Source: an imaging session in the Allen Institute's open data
# Two inhibitory populations share layer 1 of visual cortex, and one fades when a film repeats

When the last film of this session ended, nearly nine in ten of the recorded inhibitory neurons below layer 1 became less active. So did just over half of those in layer 1. The rest of the layer 1 cells did the opposite.

That moment exposed a division that had been present for 76 minutes. One group of layer 1 cells, here called followers, rose and fell with the inhibitory network beneath it. A second group, the independents, kept to a common time course of its own. The two were intermingled, and both were recruited when the mouse moved. But when one film was played twenty times over, the followers faded, while the independents and the deeper cells changed little from pass to pass. The followers were back within seconds of a different film appearing.

These are observations from one session in one mouse. The two names describe activity, and the molecular identity of the cells is unknown.

## The circuit and the experiment

Layer 1 is the thin outer sheet of the cortex. It contains the dendritic tufts of pyramidal neurons, long-range axons that bring them information from other areas, and a sparse population of inhibitory cells well placed to regulate that meeting. Four types of layer 1 interneuron are known: neurogliaform cells, canopy cells, cells rich in the α7 nicotinic receptor, and cells expressing the peptide VIP (Meng et al., 2023, Journal of Neuroscience). Layer 2/3, just below, holds a different mixture that includes many parvalbumin, somatostatin and VIP cells.

In this five-month-old male mouse, the calcium indicator jGCaMP8s was targeted to inhibitory neurons of all classes. Eight planes in primary visual cortex, each 400 µm across, were imaged about eleven times a second. They yielded 470 distinct active cells: 47 in layer 1, at a depth of 36 µm, and 423 between 86 and 302 µm. The latter count here as below layer 1, although the 86 µm plane lies near the border.

The session belongs to the passive opening stage of a learning study, with no task. The mouse watched 28 different films for 26 minutes, then one 81-second film 20 times in succession, then 27 further films for 24 minutes. It was free to turn a wheel but walked faster than 2 cm/s only 4% of the time. The pupil measurements and the films themselves were not available.

Activity is given as a percentage of each cell's usual fluorescence, meaning its level during the once-shown films with the mouse at rest, allowing for background glow and slow drift of focus. Changes are in percentage points of that level. "Rest" excludes bouts of movement and the 15 seconds after them, but includes brief twitches.

As expected, the films drove these neurons well. All but one of the 470 repeated their time course from pass to pass better than chance, with a median correlation of 0.40 between single passes. On a held-out pass, the population identified which of the film's 81 seconds was showing 98% of the time.

## Layer 1 divides cleanly in two

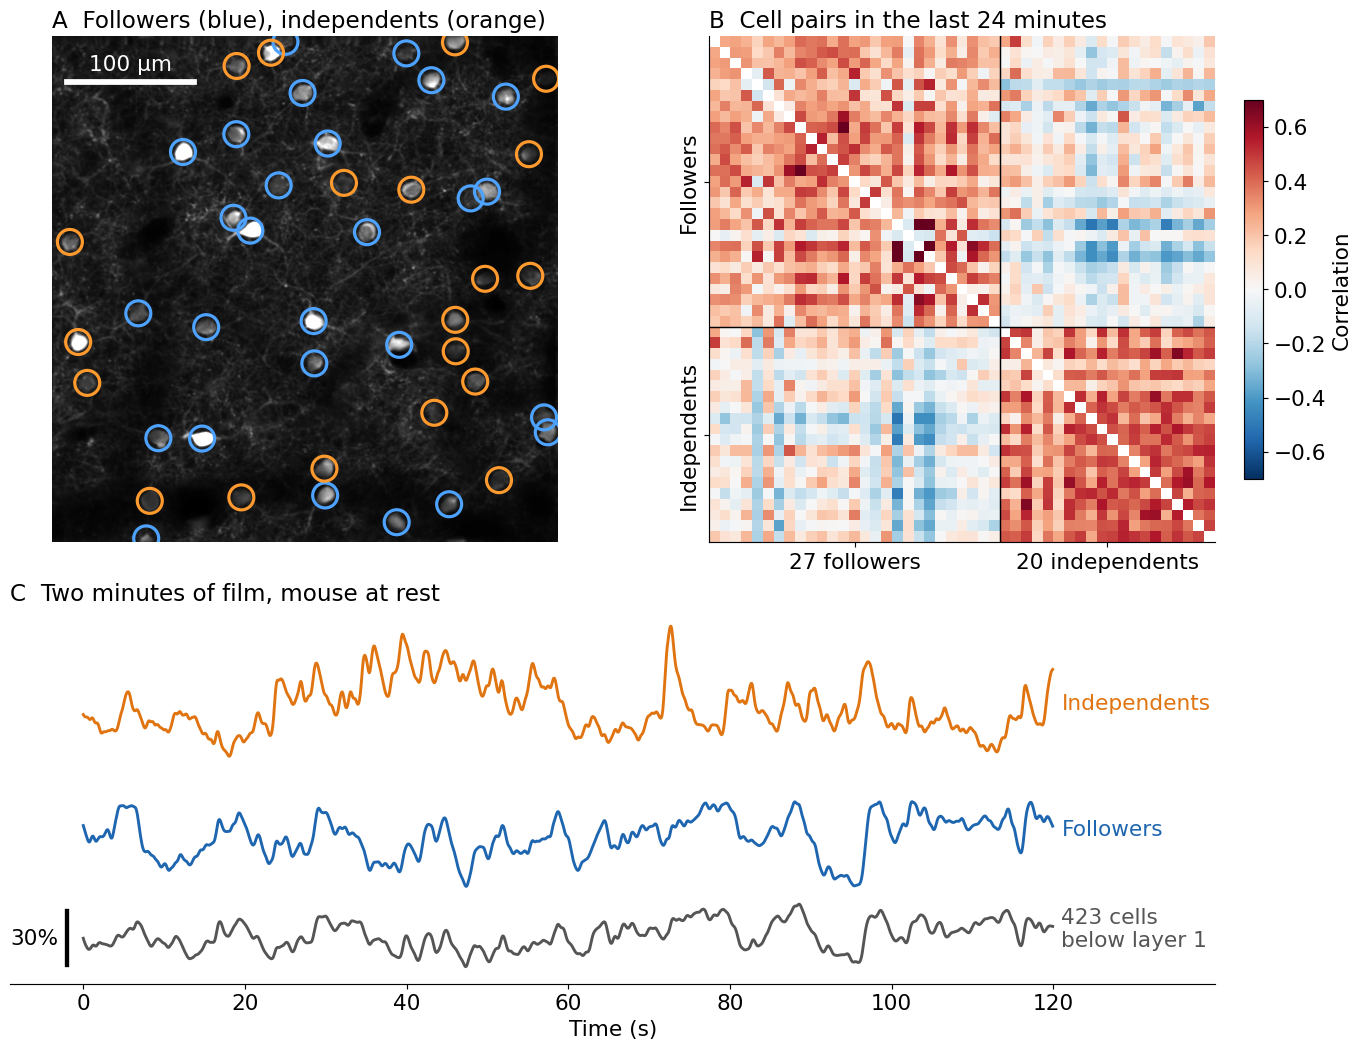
The layer 1 cells sorted into 27 followers and 20 independents by the similarity of their fluctuations. The opening films and the closing films, half an hour apart and different in content, gave the same assignment for all 47 cells. The repeated film gave the same assignment for 44.

During the closing films, pairs of followers correlated at 0.26 on average and pairs of independents at 0.36. Mixed pairs correlated at −0.01 (panel B). No deeper plane divided so sharply: sorted the same way, their two groups still correlated at 0.11 to 0.27.

At rest during the once-shown films, the followers' average activity tracked that of all the deeper cells with a correlation of 0.83. For the independents the figure was 0.03 (panel C). Their pattern was nearly confined to layer 1. A typical independent correlated at 0.59 with the average of its fellows, and only 5 of the 423 deeper cells exceeded 0.45.

Position did not explain membership (panel A). Neighbours less than 50 µm apart but in different groups correlated at 0.03, whereas members of one group more than 200 µm apart correlated at 0.28. Nor did the surrounding mesh of axons and dendrites, whose signal was almost identical around the two groups. With its glow left in, mixed pairs correlated at 0.13, against about 0.4 within groups. Cell bodies were about 15 µm across in both. Followers, however, were nearly twice as bright and fluctuated around a sustained level, while independents rose in bursts from a low one.

Such stable, intermingled groups probably reflect cell types with different inputs. The followers may share the excitation that drives layer 2/3, and the independents may listen to another source. The followers were the less uniform group and could well contain more than one type.

## Films separate the two groups, and internal state joins them

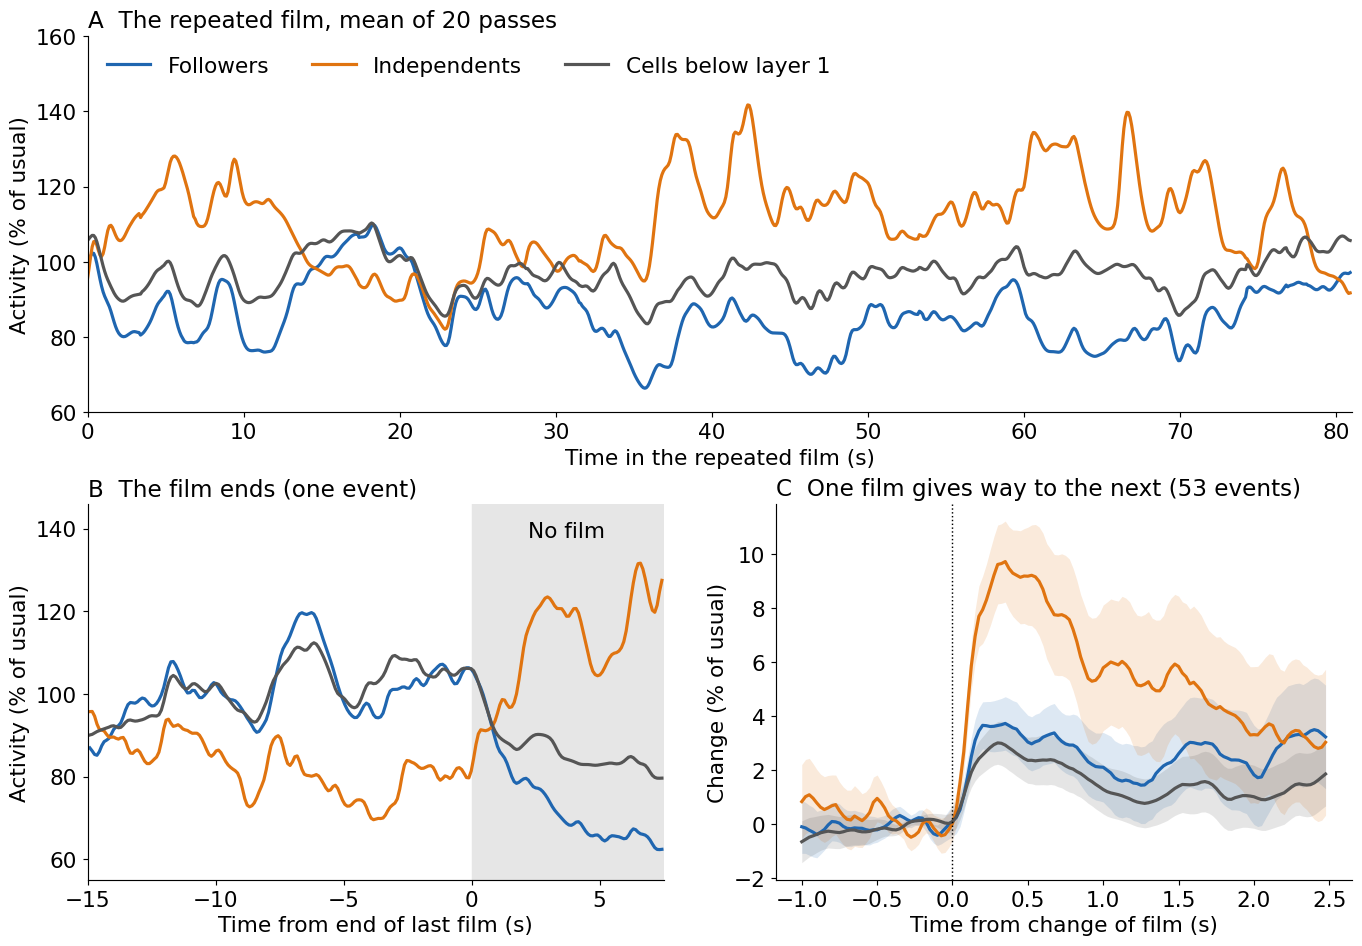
The independents were just as visual as the followers. Both groups repeated their responses to the looped film with a median single-pass correlation of 0.45. They simply preferred different moments (panel A). Their average time courses at rest correlated at −0.42. One 81-second film is too short to establish real opposition (p = 0.08 against time-shifted versions), so the safe conclusion is that the groups carry different visual signals.

Their departures from those average responses told another story. When the followers were more active than usual for a given scene, so were the independents, with a correlation of +0.56. The near-zero correlation between the groups therefore conceals a shared input, probably related to arousal, laid over different visual drives.

The independents were also the cells most sensitive to a change of film (panel C; shading shows standard errors). Across 53 transitions they rose by 9 points within about half a second, against 3 points for the followers. The difference was similar in the 21 transitions with no wheel movement. Across the whole population, this response reached half its height in roughly a tenth of a second, although the exact moment each film appeared had to be inferred. The independents thus seem to receive a fast excitatory input that signals abrupt visual change.

## The independents rise when the film stops

Imaging continued for seven seconds after the last film, presumably with a blank screen (panel B above). The followers fell from 103% to 69% of their usual level, with 25 of 27 declining. The deeper cells fell from 104% to 85%, with 369 of 423 declining. The independents climbed from 79% to 118%, and 19 of 20 took part. The last film, only 11 seconds long, had held them unusually low, so half of that climb was a return to their usual level. They stayed above it until imaging stopped, while the surrounding tissue dimmed.

This was a single event, but fewer than 0.2% of other moments in the session pulled the groups as far apart. The wheel was motionless until its record ended, two seconds after the film, and the second half of the climb came after that. The start of the session showed the mirror image: when the first film appeared, 26 of 27 followers rose and 18 of 20 independents fell. The mouse was fidgeting just beforehand, which makes that observation weaker.

Other work offers a mechanism. In auditory cortex, somatostatin cells inhibit layer 1 cells that express the marker NDNF, so strongly that those cells respond less as sounds get louder. Silencing the somatostatin cells reverses the relationship (Abs et al., 2018, Neuron). In visual cortex, layer 1 neurogliaform cells have been reported to prefer low contrast, as VIP cells do, and to respond on blank trials (Huang et al., 2024, Research Square preprint).

A reasonable guess is that the independents are such cells, briefly excited by visual change but held down by some scenes. Two results limit that idea. The looped film kept them at about 110% for 27 minutes, so sustained stimulation need not suppress them. Nor were they a mirror image of the deep inhibitory population: even with the wheel still, their correlation with the deepest cells was zero. Any inhibition must come from a subset of cells, or be balanced by shared excitation.

## The followers fade as a film repeats

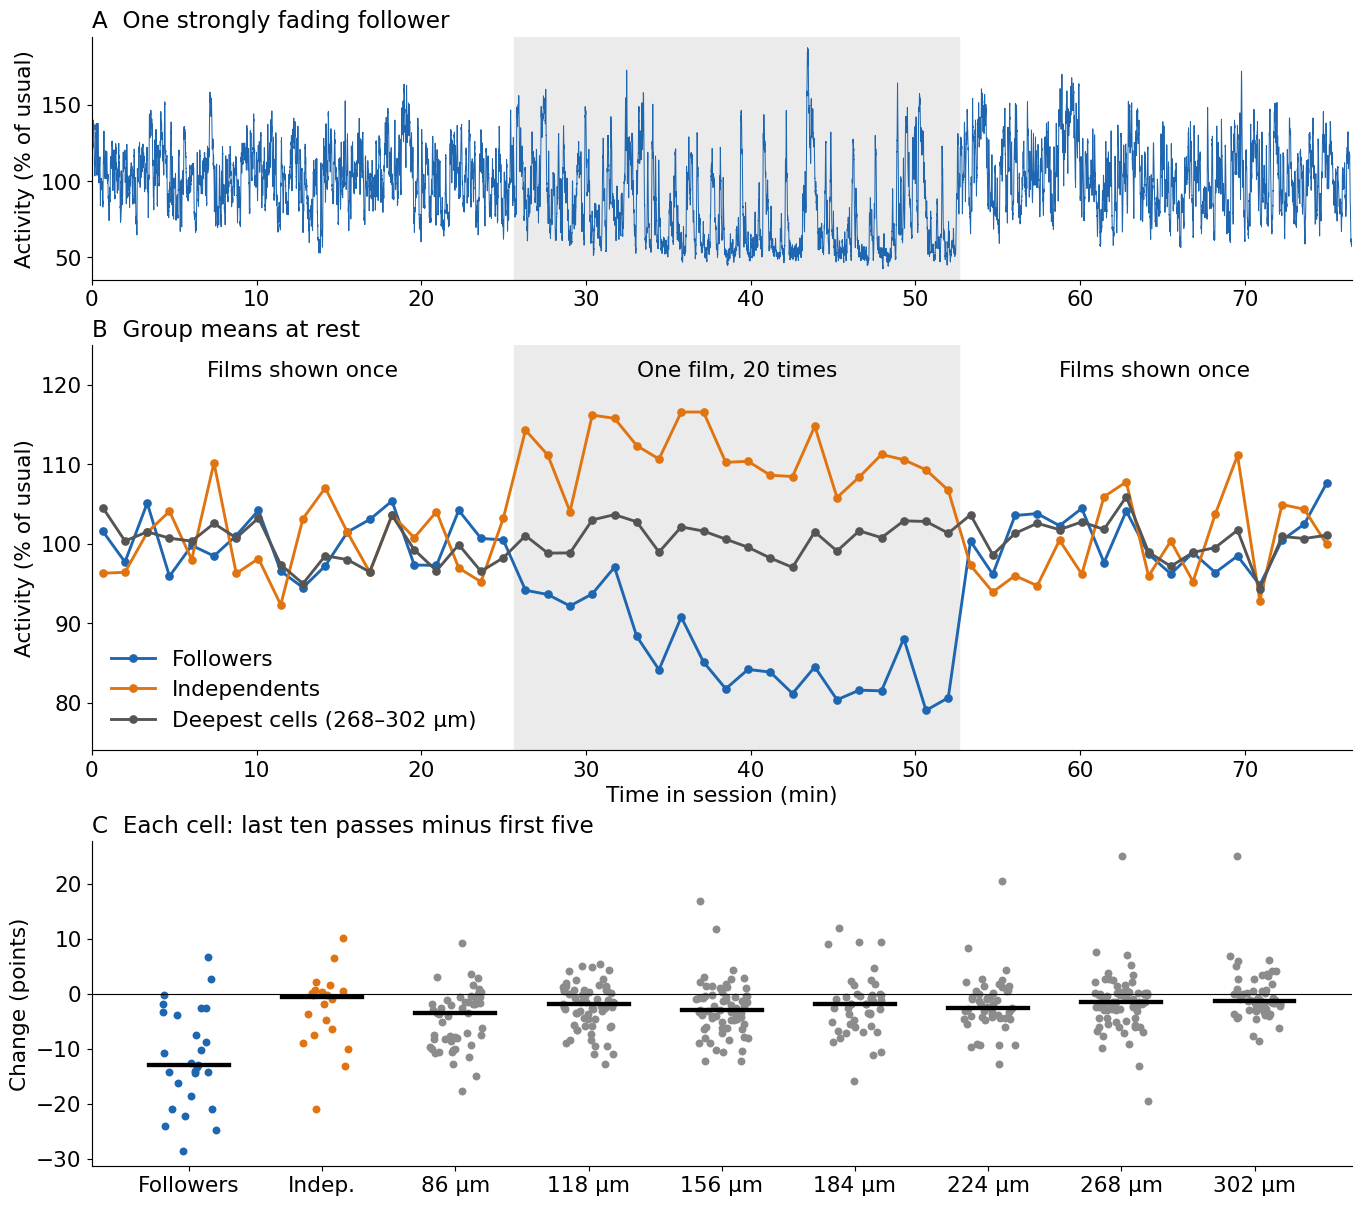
At rest, the followers averaged 94% of their usual level over the first five passes of the repeated film. They then slipped, mostly between the sixth and tenth passes, and averaged 82.5% over the last ten (panel B). The rank correlation between pass number and activity was about −0.8. Some cells went from nearly continuous activity to long quiet stretches broken by isolated peaks (panel A).

The fading was concentrated in this group. Seventeen of the 27 followers lost more than ten points, compared with 3 of 20 independents and 24 of 423 deeper cells (panel C; bars are medians, and two deep cells that rose further are drawn at +25). On average the followers lost 12 points, the independents 3, cells at 86 µm between 4 and 5, and cells at 268–302 µm about 1.

The focus drifted by about 4 µm during the session, enough to change some cells' brightness by 40% or more. Drift is nevertheless a poor explanation. The nine followers least affected by it still lost about ten points. With no allowance for drift at all, the followers jumped by 25% between the last five passes and the equivalent period after the loop. Independents in the same plane dropped by 11%, cells at 86 µm rose by 15%, and the deepest cells did not change.

Declining arousal is a stronger rival, because the mouse's small movements halved during the loop. Allowing for movement reduced the followers' loss from 0.76 to 0.61 points per pass. In moments of complete stillness the loss was about half as large, from 88% to 82%. Arousal therefore probably contributes. It is unlikely to be the whole cause, since movement excited the independents about as much as the followers, yet they hardly faded.

Not all of the difference between the looped film and the others is due to repetition. From the first pass, the followers were low and the independents were high, at about 112%. Each group's early level was more extreme than for 47 of the 49 once-shown films that contained enough rest to compare. Cells at 86–156 µm were also about 5 points low from the outset. That immediate offset most likely reflects the content of this particular film. Only the later slide is a candidate for habituation.

## The faded cells recover in seconds and still carry the film

When a different film followed the twentieth pass, the followers stood at 110% in its third second. At the same point in the looped film they had averaged 87% in early passes and 76% in quiet late ones, so the rebound mixes any release from repetition with a response to different footage. Over the first 30 seconds they held 101%, against 86% in seven quiet late passes and no more than 90% in any of them. The mouse had twitched five seconds before the change but stayed almost motionless for 36 seconds after it, so the recovery needed no startle or run. The followers then stayed near their usual level for the rest of the session.

Movement could also lift them. During bouts late in the loop they reached 117%, close to the 120% of early bouts. The cells had not lost their ability to respond.

The fading left most information about the film intact. The followers' early and late time courses correlated at 0.82, and the loss was spread over the whole film, at 8 to 16 points in each nine-second stretch. These 27 cells alone identified the current second 72% of the time in early passes and 68% in late ones. For the whole population, patterns from the first five passes identified 96% of seconds in the next five and 95% in the last five.

A loss that builds over minutes and disappears with different footage suggests weakening of the particular inputs that the film uses, or of a feedback signal that favours new material. There is a slower precedent: layer 1 NDNF cells in auditory cortex respond less, in a later session, to repeated sounds that predict nothing (Abs et al., 2018). That marker covers about two-thirds of layer 1 interneurons, so both groups might carry it. Growing inhibition is an alternative, since somatostatin cells in visual cortex become more active as a stimulus grows familiar over days (Hayden et al., 2021, Journal of Neuroscience). But if somatostatin cells restrain the independents, their recruitment should have suppressed that group too, and it barely changed. The looped film was never shown again, so this session cannot say whether a lasting memory formed.

## A twitch recruits four cells in five

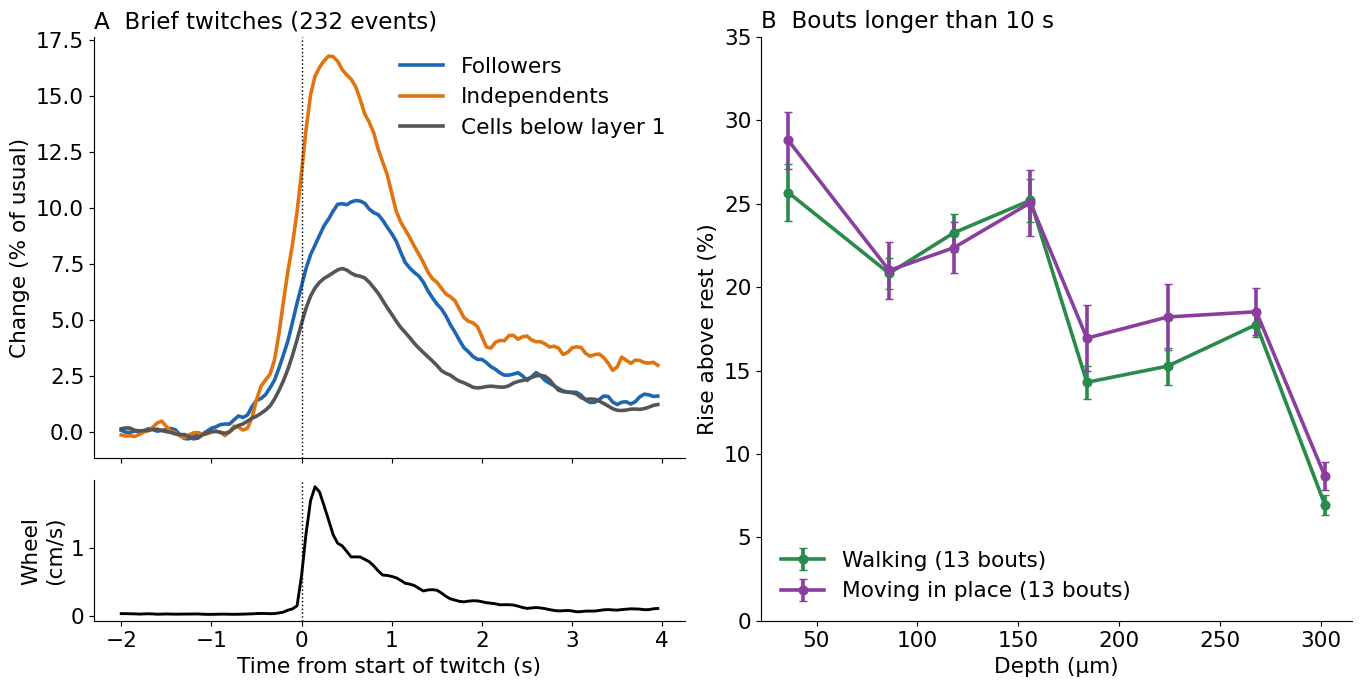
At rest the mouse twitched five or six times a minute. A typical twitch lasted about a second and rocked the wheel, leaving it only 3 mm from where it began. Across 232 isolated twitches, 374 of the 470 cells rose more than chance allowed and only 11 fell. The independents peaked at 17 points, the followers at 10 and the deeper cells at 7 (panel A).

Activity was already at least halfway to its peak when the wheel began to turn, and it outlasted the sharpest part of the movement. That timing, and the overwhelmingly positive sign, argue against displacement of the image as the main cause. They fit a central signal that accompanies the start of movement, although the body may stir before the wheel does. During the loop, 84–91% of the twitch response remained beyond what the film alone predicted.

The film also influenced when the mouse moved. In 11 of 20 passes a movement began within the same 1.5-second window, 42 seconds into the film, against three passes for an average window (p = 0.02, allowing for the choice of window). The independents' tallest peak falls at about that moment, but it appears to be visual. It began more than a second before the typical movement, and reached 141% in passes where a movement started then and 146% in the others. The same scene probably drove both the cells and the mouse. The two groups' film responses remained different when moments of movement were left out, correlating at −0.36.

## Moving in place works about as well as walking

Longer bouts of movement raised activity in 407 cells and lowered it in 15. Forward progress was unnecessary. Thirteen walking bouts, averaging 2.8 cm/s, raised the population by 19%. Thirteen long bouts in which the mouse jostled the wheel, advancing only 0.4 cm/s, raised it by 20%. Walking came mostly earlier in the session, but the two were also similar during the loop, when both occurred. The same cells responded to both, with a correlation of 0.90 between their response sizes.

Depth mattered more than the kind of movement (panel B above). Over all bouts, the rise was 21–26% in the planes from 36 to 156 µm, 15–17% from 184 to 268 µm, and about 8% at 302 µm. Followers and independents rose almost equally, by 27% and 24%.

Interneuron subtypes are known to differ systematically in how brain state affects them (Bugeon et al., 2022, Nature), so the gradient probably reflects the changing mixture of types with depth. A neuromodulator such as acetylcholine is a plausible common drive, though none was measured. Within a walk, each extra centimetre per second added a little under one point, so speed might matter more in a mouse that ran fast.

## What this suggests about layer 1

In this mouse, layer 1 carried two inhibitory signals. One tracked the local network and weakened as one film repeated. The other marked abrupt visual change and rose when the picture disappeared. Movement raised both. Averaged together, they could hide each other: when the last film ended, the layer 1 mean moved only from 93% to 90%, although each group shifted by more than 30 points.

If both groups inhibit pyramidal tufts, then repetition and the absence of a stimulus would each shift the source of that inhibition from followers towards independents. That remains a guess, because no excitatory cells were recorded. Identifying the two groups molecularly, and looping several different films while measuring the pupil, would show whether they are distinct cell types and whether the followers really track familiarity.

